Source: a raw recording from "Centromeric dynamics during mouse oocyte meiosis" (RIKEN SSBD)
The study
The project collects confocal time-lapses of mouse oocytes in meiosis, concerning SUMO, PIAS ligases (which attach SUMO to proteins), Sgo2 and PP2A at centromeres, and centromeric cohesion.

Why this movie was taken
It is one of several recordings of oocytes expressing mNeonGreen-PIAS1(dn), the dominant-negative C350S form of this SUMO ligase; other oocytes in the set express mNeonGreen-CENP-C instead. Left panel: fluorescence, with the PIAS1(dn) fusion in green and H2B-mCherry (chromosomes) in magenta, as a maximum projection of 10 planes 2.7 µm apart, so depth is lost and overlapping structures merge. Right panel: transmitted light, middle plane only. The field is 30 µm wide, 0.068 µm per pixel; 59 frames about 15 min apart, 0 to 872.7 min. The stage at the first frame and any treatment times are not recorded. Jumps of the whole field are probably microscope re-centring. Images are smoothed, gamma 0.8, with one fixed contrast per channel; a weak channel may show mostly background, and bleaching is uncorrected.

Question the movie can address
Where is the PIAS1(dn) fusion over time, and how do the chromosomes behave in an oocyte expressing it? The record states no specific question.

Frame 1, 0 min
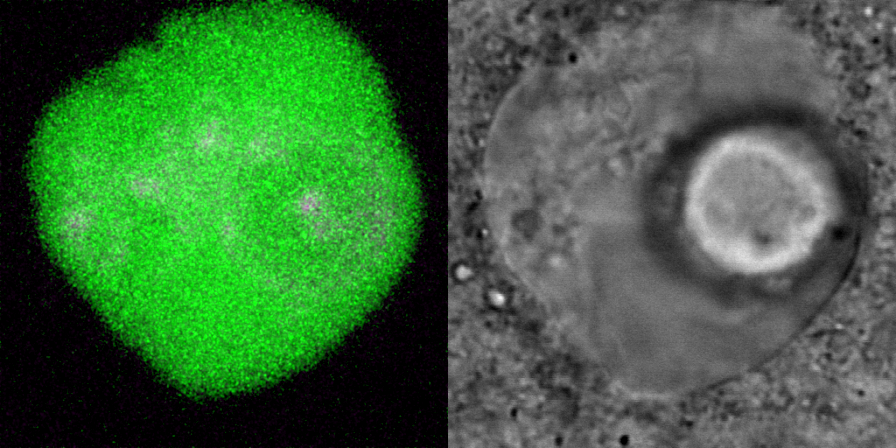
This mouse oocyte is in prophase of meiosis I, with its nucleus, the germinal vesicle, still intact. The transmitted-light plane shows a smooth nuclear boundary against granular cytoplasm and one large, round nucleolus about 10 µm across. The PIAS1(dn) fusion fills the nucleus, about 26 µm wide and slightly lobed, and is nearly undetectable in the cytoplasm, so the envelope is still keeping nuclear and cytoplasmic contents apart and the protein is probably being imported and retained. It is no brighter over the densest chromatin than elsewhere in the nucleus, but a small centromeric pool would be hard to see against this strong nucleoplasmic signal in a projection.

H2B-mCherry is faint but shows a rim of chromatin around the nucleolus, about 10–11 µm across, a looser network beside it, and several bright patches, one projected over the nucleolus, that are probably chromocentres (clustered centromeric heterochromatin). A rim with chromatin still spread elsewhere fits a surrounded-nucleolus or intermediate state, which in mice largely predicts the ability to resume meiosis (PMC10380668). Bivalents are not yet condensed into compact bodies.

In other work, rising CDK1 activity dissolves the envelope, a spindle assembles and aligns the bivalents, and separase then cleaves arm cohesin, while Sgo2–PP2A protects centromeric cohesin for meiosis II. PIAS ligases promote SUMO attachment; the C350S mutant lacks ligase activity (PMC4278292) and should interfere with the endogenous enzyme. The recording can show whether this oocyte resumes meiosis, where the fusion goes and how the chromosomes behave, though on its own it cannot assign cause.

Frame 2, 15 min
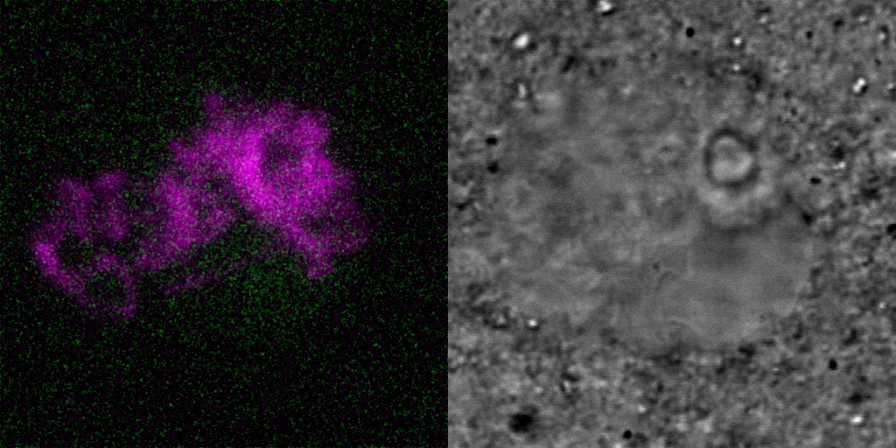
The oocyte has resumed meiosis: its germinal vesicle has broken down within this interval, probably under rising CDK1 activity, so it was probably already committed when recording began. The smooth nuclear boundary is gone, and the PIAS1(dn) fusion has fallen almost to background. Dilution into the much larger cytoplasm is the simplest explanation, though degradation could contribute; a faint haze remains below the chromatin, and no centromeric foci are visible. A granule-poor area still marks the former nucleus, so large organelles have not yet filled it.

The nucleolus is disassembling, its profile down from about 10 to under 4 µm in this plane. H2B-mCherry now outlines irregular, connected chromatin about 22 µm across, with its densest part curving around the nucleolar remnant. Its stronger signal fits condensation, perhaps with added histone binding, but individual bivalents are not yet resolved.

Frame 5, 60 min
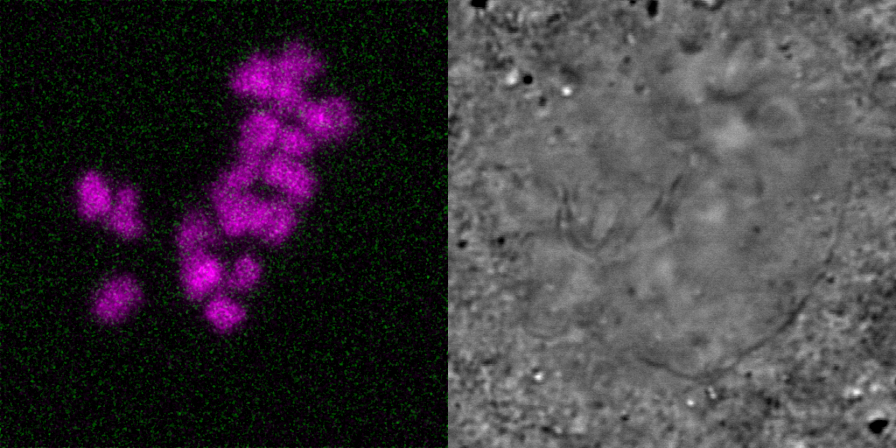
The oocyte has moved into early prometaphase I, with its chromatin condensing into separate bivalents. The connected network breaks into lumps by 30 min, gathers into an elongated mass with three outlying bodies by 45 min, then loosens by 60 min into compact bodies, mostly 2–3 µm wide, in a band about 20 µm long. Overlap prevents a reliable count of the 20 bivalents expected in mouse. In other oocytes, early microtubules gather bivalents and then spread them over the growing spindle; that may be happening here, but no spindle is labelled. The three outliers have not joined the band.

The nucleolus is no longer recognisable from 30 min. Granules remain excluded from the former nuclear area, and fine curved lines along its edge and within it are probably envelope remnants or ER membranes, so the boundary's disappearance at 15 min may not have been complete.

The last PIAS1(dn) haze is gone, with no centromeric foci above background; a small bound pool could still escape detection.

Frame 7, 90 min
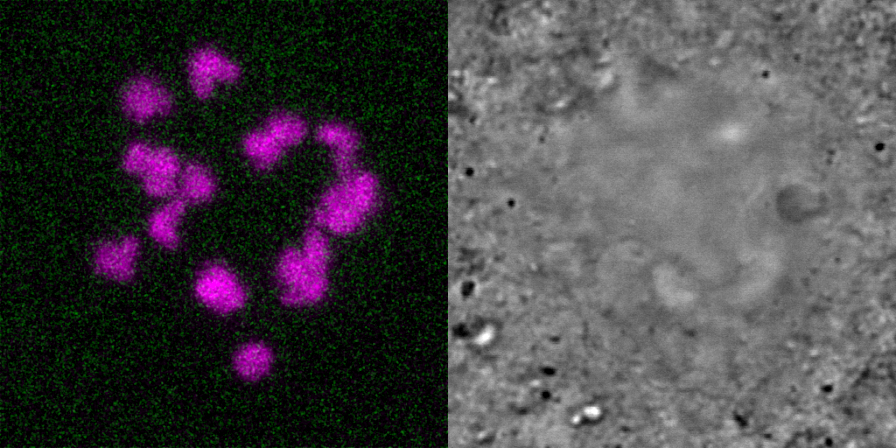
The bivalents are leaving the central band and spreading outward, as in progressing prometaphase I. By 75 min the band has broken up into better separated bodies, some V-shaped or two-lobed as expected of homologues linked by chiasmata. By 90 min they form an irregular, gapped ring about 20 µm across around a chromatin-free centre 7–8 µm wide. The earlier outliers no longer stand apart from the rest.

In other mouse oocytes, the first spindle is a ball, and bivalents move along its surface to form a "prometaphase belt" before stable biorientation (PMC12457643). That probably explains the ring, although the spindle is unlabelled and a projected shell could look similar.

The curved membrane lines fade to faint traces, and granules reach further into the former nuclear area, so remaining envelope or ER sheets are probably dispersing or leaving this plane.

PIAS1(dn) shows no centromeric foci. Its channel is no longer at its minimum: after staying flat from 30 to 60 min, the diffuse signal rises by more than half by 90 min across the field. New fusion made and left in the cytoplasm would do this; a change of depth or autofluorescence could contribute.

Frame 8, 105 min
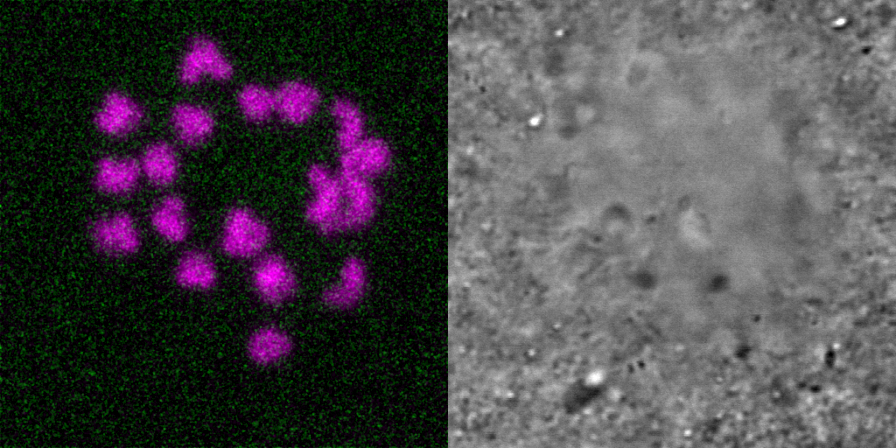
The oocyte continues through prometaphase I as its bivalents separate from one another and spread around the ring. Clusters along one side have resolved into single compact bodies 2–3 µm wide, so about 17 or 18 can now be told apart, approaching the expected 20; the rest probably overlap in the crowded group on the opposite side. The ring stays about 20 µm across and its chromatin-free centre is only slightly wider, so this interval mainly brought redistribution rather than expansion. Growing microtubules and kinetochore attachments could drive that, with further condensation sharpening the bodies. No metaphase plate has formed, and one V-shaped bivalent still suggests homologues joined by a chiasma.

The curved membrane lines are no longer distinct, but a smooth, granule-poor zone persists beneath the ring, compatible with an unlabelled spindle region that excludes large organelles.

PIAS1(dn) still shows no centromeric foci. Its faint diffuse signal is perhaps slightly higher, including within the ring, but remains too close to background to indicate spindle association.

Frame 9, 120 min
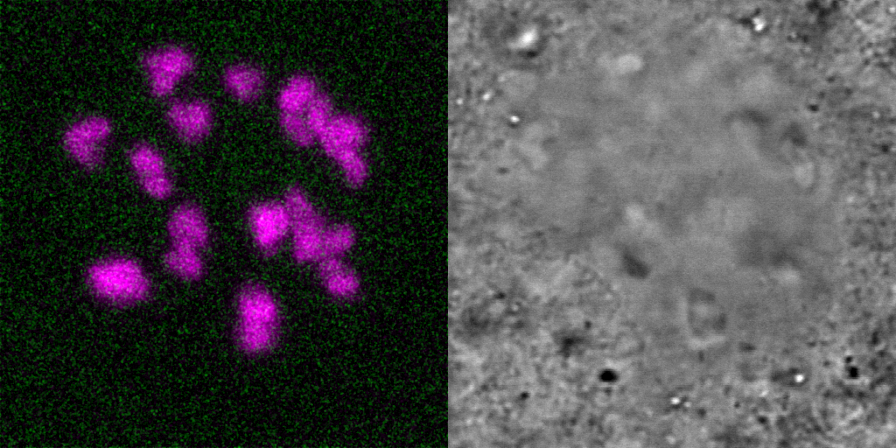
The bivalents are still being actively rearranged in prometaphase I. Neighbours have regrouped into new clusters on one side of the ring and wider gaps on the other, yet the array remains about 20 µm across and has not flattened into a plate. Turnover of early kinetochore attachments and sliding along microtubules probably drive this, though individual bivalents cannot be followed reliably across 15 min.

Several bodies are now elongated and two-lobed, about 4–5 µm long. They could be bivalents whose homologues are being pulled apart while chiasmata hold them, or pairs overlapping in depth. They share no clear axis, so stable biorientation is not established. Three brighter bodies are probably stacked bivalents or bivalents seen end-on, rather than newly condensed ones, and overlap still prevents a full count.

The granule-poor zone persists and looks slightly broader in this plane, compatible with a growing spindle region. PIAS1(dn) shows no centromeric foci, only the faint diffuse signal seen before.

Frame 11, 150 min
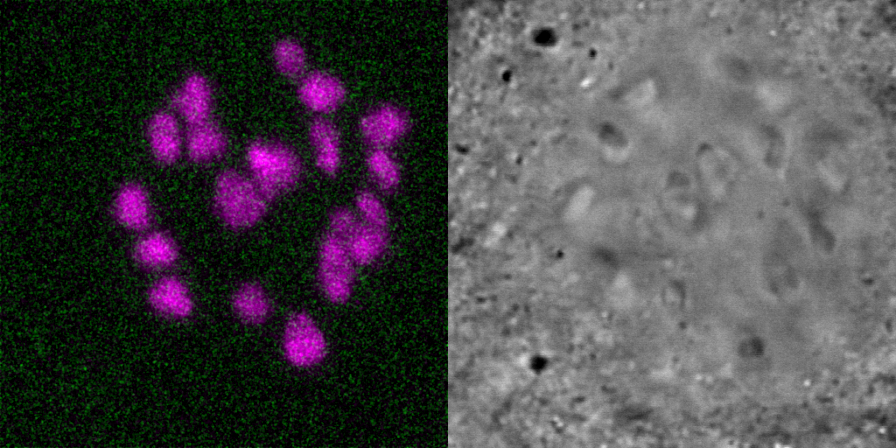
The oocyte remains in prometaphase I, and its bivalents keep moving without forming a plate. By 135 min a bright, elongated body at one edge of the array has given way to two neighbours, and by 150 min about 19 bodies can be told apart. This supports the earlier view that the brightest bodies were overlapping bivalents, now spread more evenly.

The array stays about 20–22 µm across, but two broad bodies now lie well inside the ring. They could be bivalents on the near or far side of a ball-like spindle, or ones moving inward. A shell of bivalents seen in projection therefore becomes at least as plausible as a flat belt. Most bodies are rounded; about four slim ones, mostly on one side, lie within about 25° of each other at 150 min, too few to establish a common bipolar pull.

Many oval bivalent profiles show in transmitted light within a granule-poor zone that now surrounds most of the array, as expected if a spindle region excludes large organelles. PIAS1(dn) still shows no centromeric foci above its faint, diffuse signal.

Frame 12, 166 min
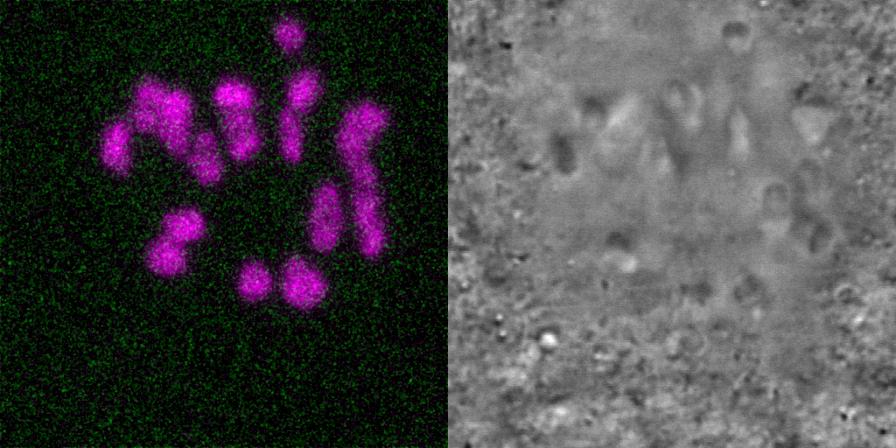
The oocyte is still in prometaphase I, but several bivalents now lie roughly parallel, a possible first sign that a shared spindle axis is emerging. At least five elongated bodies, including a clear 5 µm oval and a slim one nearly 4 µm long, point in a similar direction, within about 40° of each other, and continue the weak trend of the few slim bodies at 150 min. Pulling from opposite poles would stretch chiasma-linked homologues this way, but chance alignment or end-to-end overlap could mimic it, especially in the two longest bodies. Rounder bivalents at the far edge do not share the axis, and no plate has formed, so any biorientation is partial.

The two broad central bodies are gone from the middle, leaving it chromatin-free again, and more bivalents crowd one half of the array. They have probably slid along the surface of the unlabelled spindle. The array still spans about 19–20 µm within its granule-poor zone, and PIAS1(dn) shows no centromeric foci.

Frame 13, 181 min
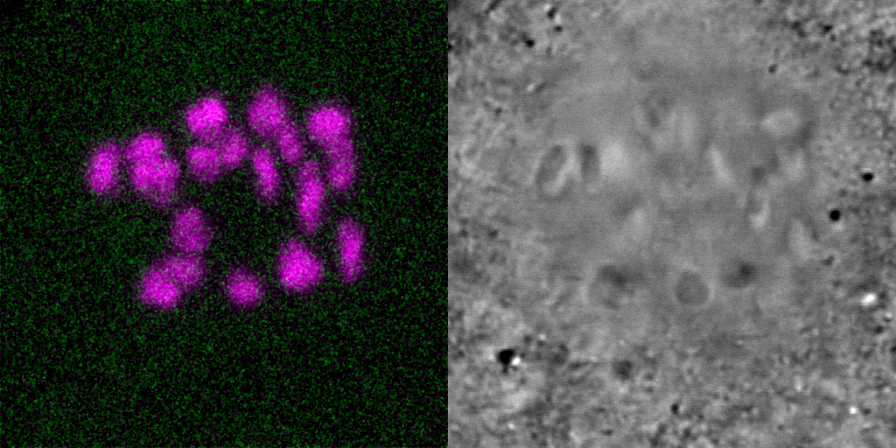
The oocyte remains in prometaphase I, but its bivalents are drawing together. The body that lay apart at one edge of the array has probably joined its neighbours, and the array has shortened from about 20 to 15 µm along the axis the elongated bivalents share, while staying about 19 µm wide across it. Congression toward a future spindle equator would do this, although most of the shortening comes from that one outlier and no plate has formed.

At least four slim bodies on one side, about 3.5–5 µm long, still lie nearly parallel. Persistence of this shared direction makes chance alignment less likely and fits opposing pull on chiasma-linked homologues. The opposite side keeps rounder, clustered bodies, so tension is probably uneven or some bivalents are seen end-on. About 18 bodies can be told apart around a centre that is still chromatin-free.

The granule-poor zone still surrounds the array, and PIAS1(dn) shows no centromeric foci.

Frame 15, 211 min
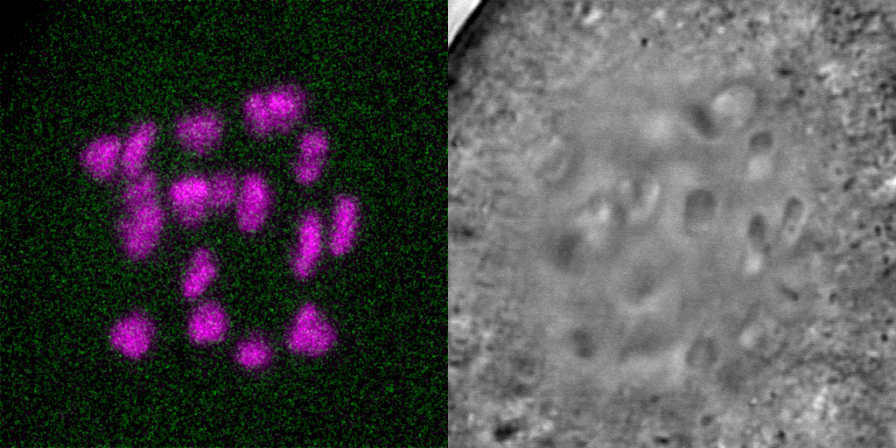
The oocyte remains in prometaphase I, and the congression suggested at 181 min has not held. The array has lengthened again, from about 15 to 19 µm, while its width stays near 18–19 µm, so the earlier shortening was probably a passing rearrangement or a tilt seen in projection. At 196 min five bodies lay apart from the main group; by 211 min bivalents are spread through the interior, giving about 18 distinguishable bodies and no plate.

Several slim or two-lobed bodies, about 3.5–5 µm long, still lie nearly parallel, now tightly enough that chance is unlikely, but their common axis has turned by roughly 15–20°, mostly after 196 min. Turning together fits a shared spindle axis, although rolling of the whole oocyte would look the same. Rounder bodies remain, so full biorientation is not established.

The oocyte edge is now in view, and the PIAS1(dn) channel darkens beyond it. The haze therefore comes at least partly from cytoplasm, as fusion or autofluorescence; because it has kept rising since 60 min, leftover nuclear protein alone is a poor explanation and newly made fusion is likely. Centromeric foci remain undetectable.

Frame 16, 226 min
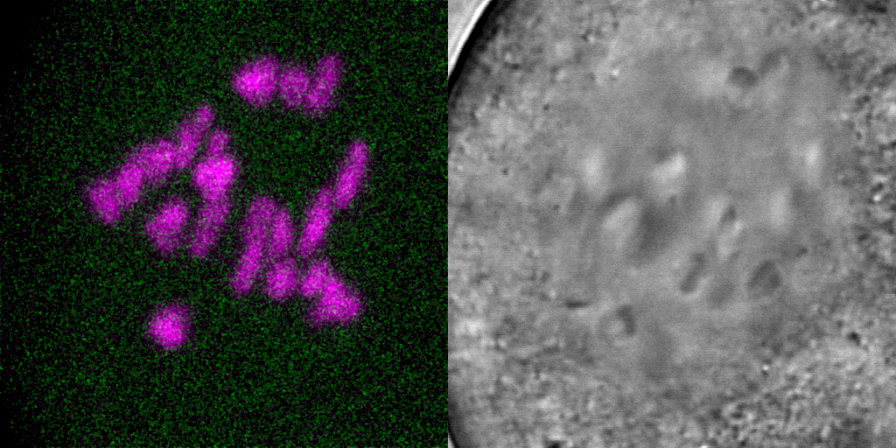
The oocyte appears to be renewing congression in prometaphase I, with more bivalents coming under opposing pull along one axis. Where they were scattered through the interior at 211 min, most now lie in a loose, slanting band, roughly 17–20 µm long and up to 12 µm deep, running across the direction in which the slim bivalents point. That is the geometry expected of a forming spindle equator. Three bivalents remain off one side of the band and one round body off the other, so this is not yet a plate, and the 181 min shortening did not last.

More bodies are slim, about 5 µm long and under 2 µm wide, and nearly parallel, probably chiasma-linked homologues stretched by kinetochore microtubules. A still longer one, about 7 µm, is probably two overlapping bivalents. Rounder bodies may lack tension or be seen end-on.

The granule-poor zone still encloses the array. PIAS1(dn) shows only diffuse cytoplasmic haze, without centromeric foci.

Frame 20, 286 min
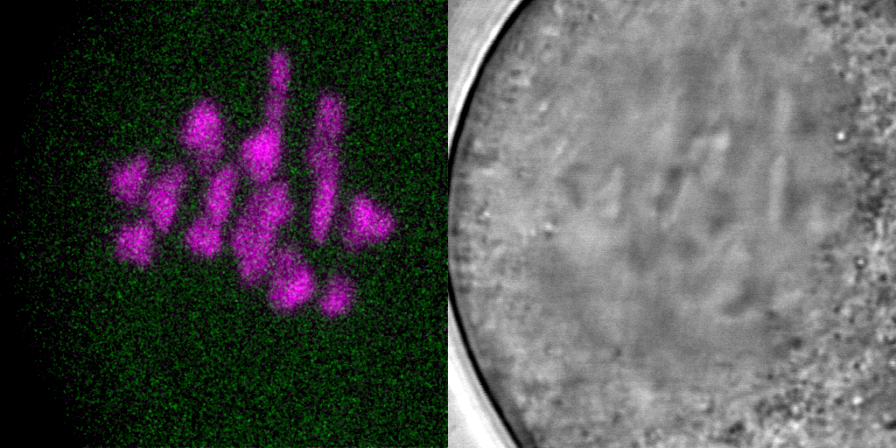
Bipolar pull is becoming more consistent in this prometaphase oocyte, but congression is still incomplete. The off-band bivalents come closer one after another: the group of three is reduced to a single outlier by 241 min, and the lone round body lies next to the others by 256 min. By 271 min most chromatin forms a band about 11 µm deep, with two slim bivalents reaching beyond it along the axis. The band then loosens by 286 min to about 17–18 µm overall, so no plate has formed.

The slim bivalents stay nearly parallel while their shared axis turns by roughly 20–25°, consistent with a rotating spindle or rolling oocyte. The roughly 10 µm rod is probably two stretched bivalents end to end, since transmitted light resolves two slim profiles there; homologues pulling apart are less likely. Faint parallel streaks beside the array at 256 min could be spindle fibres. Rounder bodies still suggest uneven tension or end-on views. PIAS1(dn) shows no centromeric foci.

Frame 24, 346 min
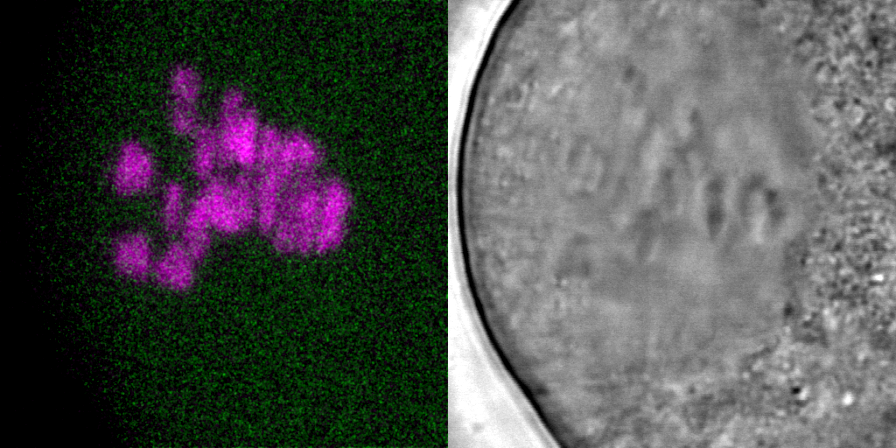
The oocyte keeps working toward alignment in prometaphase I, but still has no stable plate. Two slim bivalents that reached beyond the band along the spindle axis still protrude at 316 min, then draw in by 331 min, while the array shortens along that axis from about 17 µm at 301 min to 15 and then 14 µm. By 346 min most chromatin is gathered in a crowded mass about 11–12 µm across on the side away from the cortex, leaving a slim two-lobed bivalent and several rounder bodies behind on the cortical side. Unequal kinetochore–microtubule pull probably explains the stragglers.

The 10 µm rod separates into two bodies by 316 min, the outer one about 5 µm long and bivalent-sized; this supports two bivalents end to end over homologues pulling apart. The shared axis is less obvious at 346 min, because bivalents overlap and many look broader; the spindle may have tilted, or some may have lost tension. Faint parallel streaks beside the array at 331 min could again be spindle fibres. PIAS1(dn) shows no centromeric foci.

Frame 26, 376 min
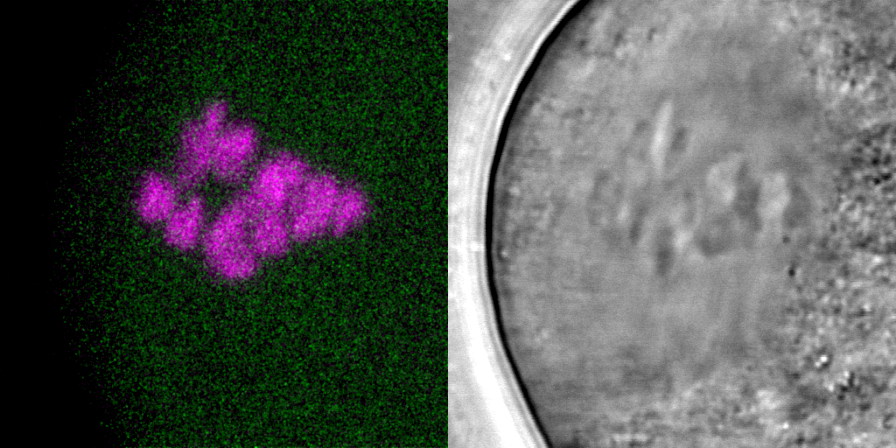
The oocyte comes closest yet to a metaphase plate, then partly loses that order, so it is best read as late prometaphase I. By 361 min the cortical-side stragglers have joined the rest, and most chromatin forms a slanting band about 16 µm long and 10–11 µm deep. Several slim bivalents cross it nearly parallel, and faint streaks beside the array share their direction. This fits a bipolar spindle pulling chiasma-linked homologues toward opposite poles, and the axis lost at 346 min was therefore probably obscured by tilt or only briefly relaxed.

By 376 min the bivalents stay gathered, but many look broader and a gap about 2 µm wide opens within the array. Spindle tilt or continuing attachment correction could explain this. No homologue separation is visible.

The chromatin is now drifting toward the nearest cortex: its centre, which stayed about 17 µm away until 316 min, is about 15 µm away at 346 min and 13.5 µm at 376 min, although the closest chromatin remains 6–7 µm off because the array has also compacted. That fits slow spindle migration, in other mouse oocytes driven by actin (PMC6959240). The inferred spindle axis runs roughly along this cortex, so the approach seen here is sideways and not pole-first. PIAS1(dn) shows no centromeric foci.

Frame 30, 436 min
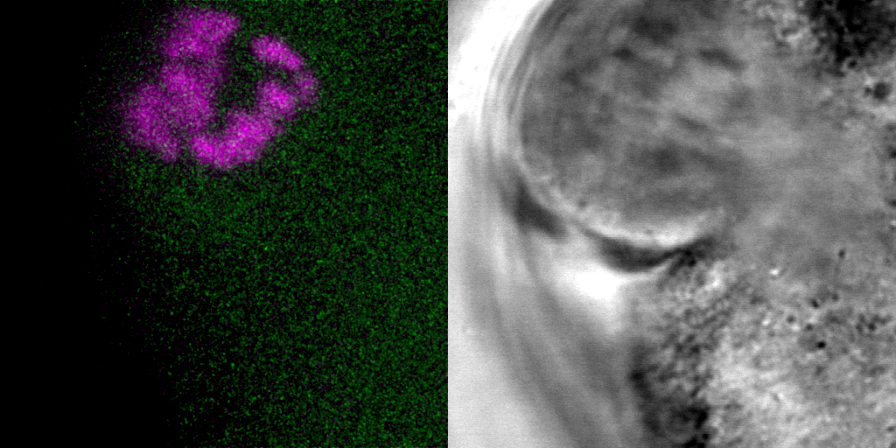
The oocyte appears to enter anaphase I and begin unequal division without having shown a stable metaphase plate. The bivalents loosen from 391 min, and by 406 min several slim ones again lie parallel with rounder stragglers on the cortical side. At 421 min, with the array's centre now about 12 µm from the cortex, the crowded band gives way to smaller bodies in gapped rows across about 16 µm. Well over 20 seem distinguishable, which suggests homologues parting after separase cleaves arm cohesin, though an end-on view of spread bivalents could look similar.

By 436 min a smooth protrusion, at least 16 µm deep in view and bounded by a deep cleft, bulges from the cortex. In other mouse oocytes the membrane first protrudes during anaphase I, never before it, as formin-built actin pushes the spindle into the cortex (PMC6168559), so this supports anaphase. The visible chromatin lies within the protrusion as a ring-like array about 13 µm across, made of a blurred outer mass and a sharper inner chain around a gap of 3–4 µm. Its total H2B-mCherry is only a little over half of that at 421 min, so it is probably mainly the polar body set, with the other out of range or stacked behind it in depth. Correct segregation cannot be judged.

PIAS1(dn) shows no centromeric foci.

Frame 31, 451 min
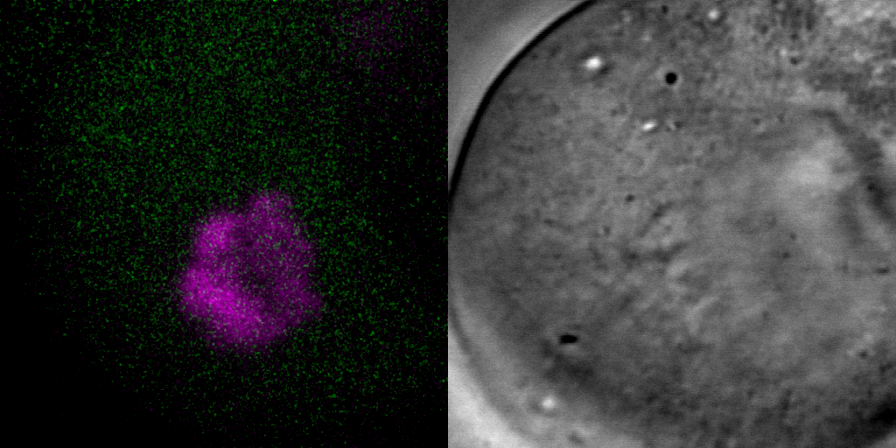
The oocyte's chromosomes have drawn together into one compact rosette, as expected of a homologue set clustering late in anaphase I or in telophase I and seen nearly end-on along the spindle. The ring-like array of 436 min has tightened into a blurred ring about 9 by 11 µm with a dim centre, in which single bodies no longer stand out. The field and probably the depth have shifted, however, so a changed view explains part of this, and two sets stacked in projection could look the same.

A very faint H2B-mCherry patch about 18 µm away, at the edge of the field, could be the other set, out of range, but is too weak to identify.

The rosette lies in smooth, granule-poor cytoplasm inside a broad, rounded outline roughly 30 µm across, as expected of the enlarged protrusion. A dark curved line with a bright margin runs between the rosette and the faint patch and is probably the cleft or cleavage furrow, which would put the rosette on the polar body side; whether extrusion is complete cannot be judged. PIAS1(dn) remains diffuse, and dimmer here together with H2B-mCherry, which fits greater depth; no centromeric foci appear.

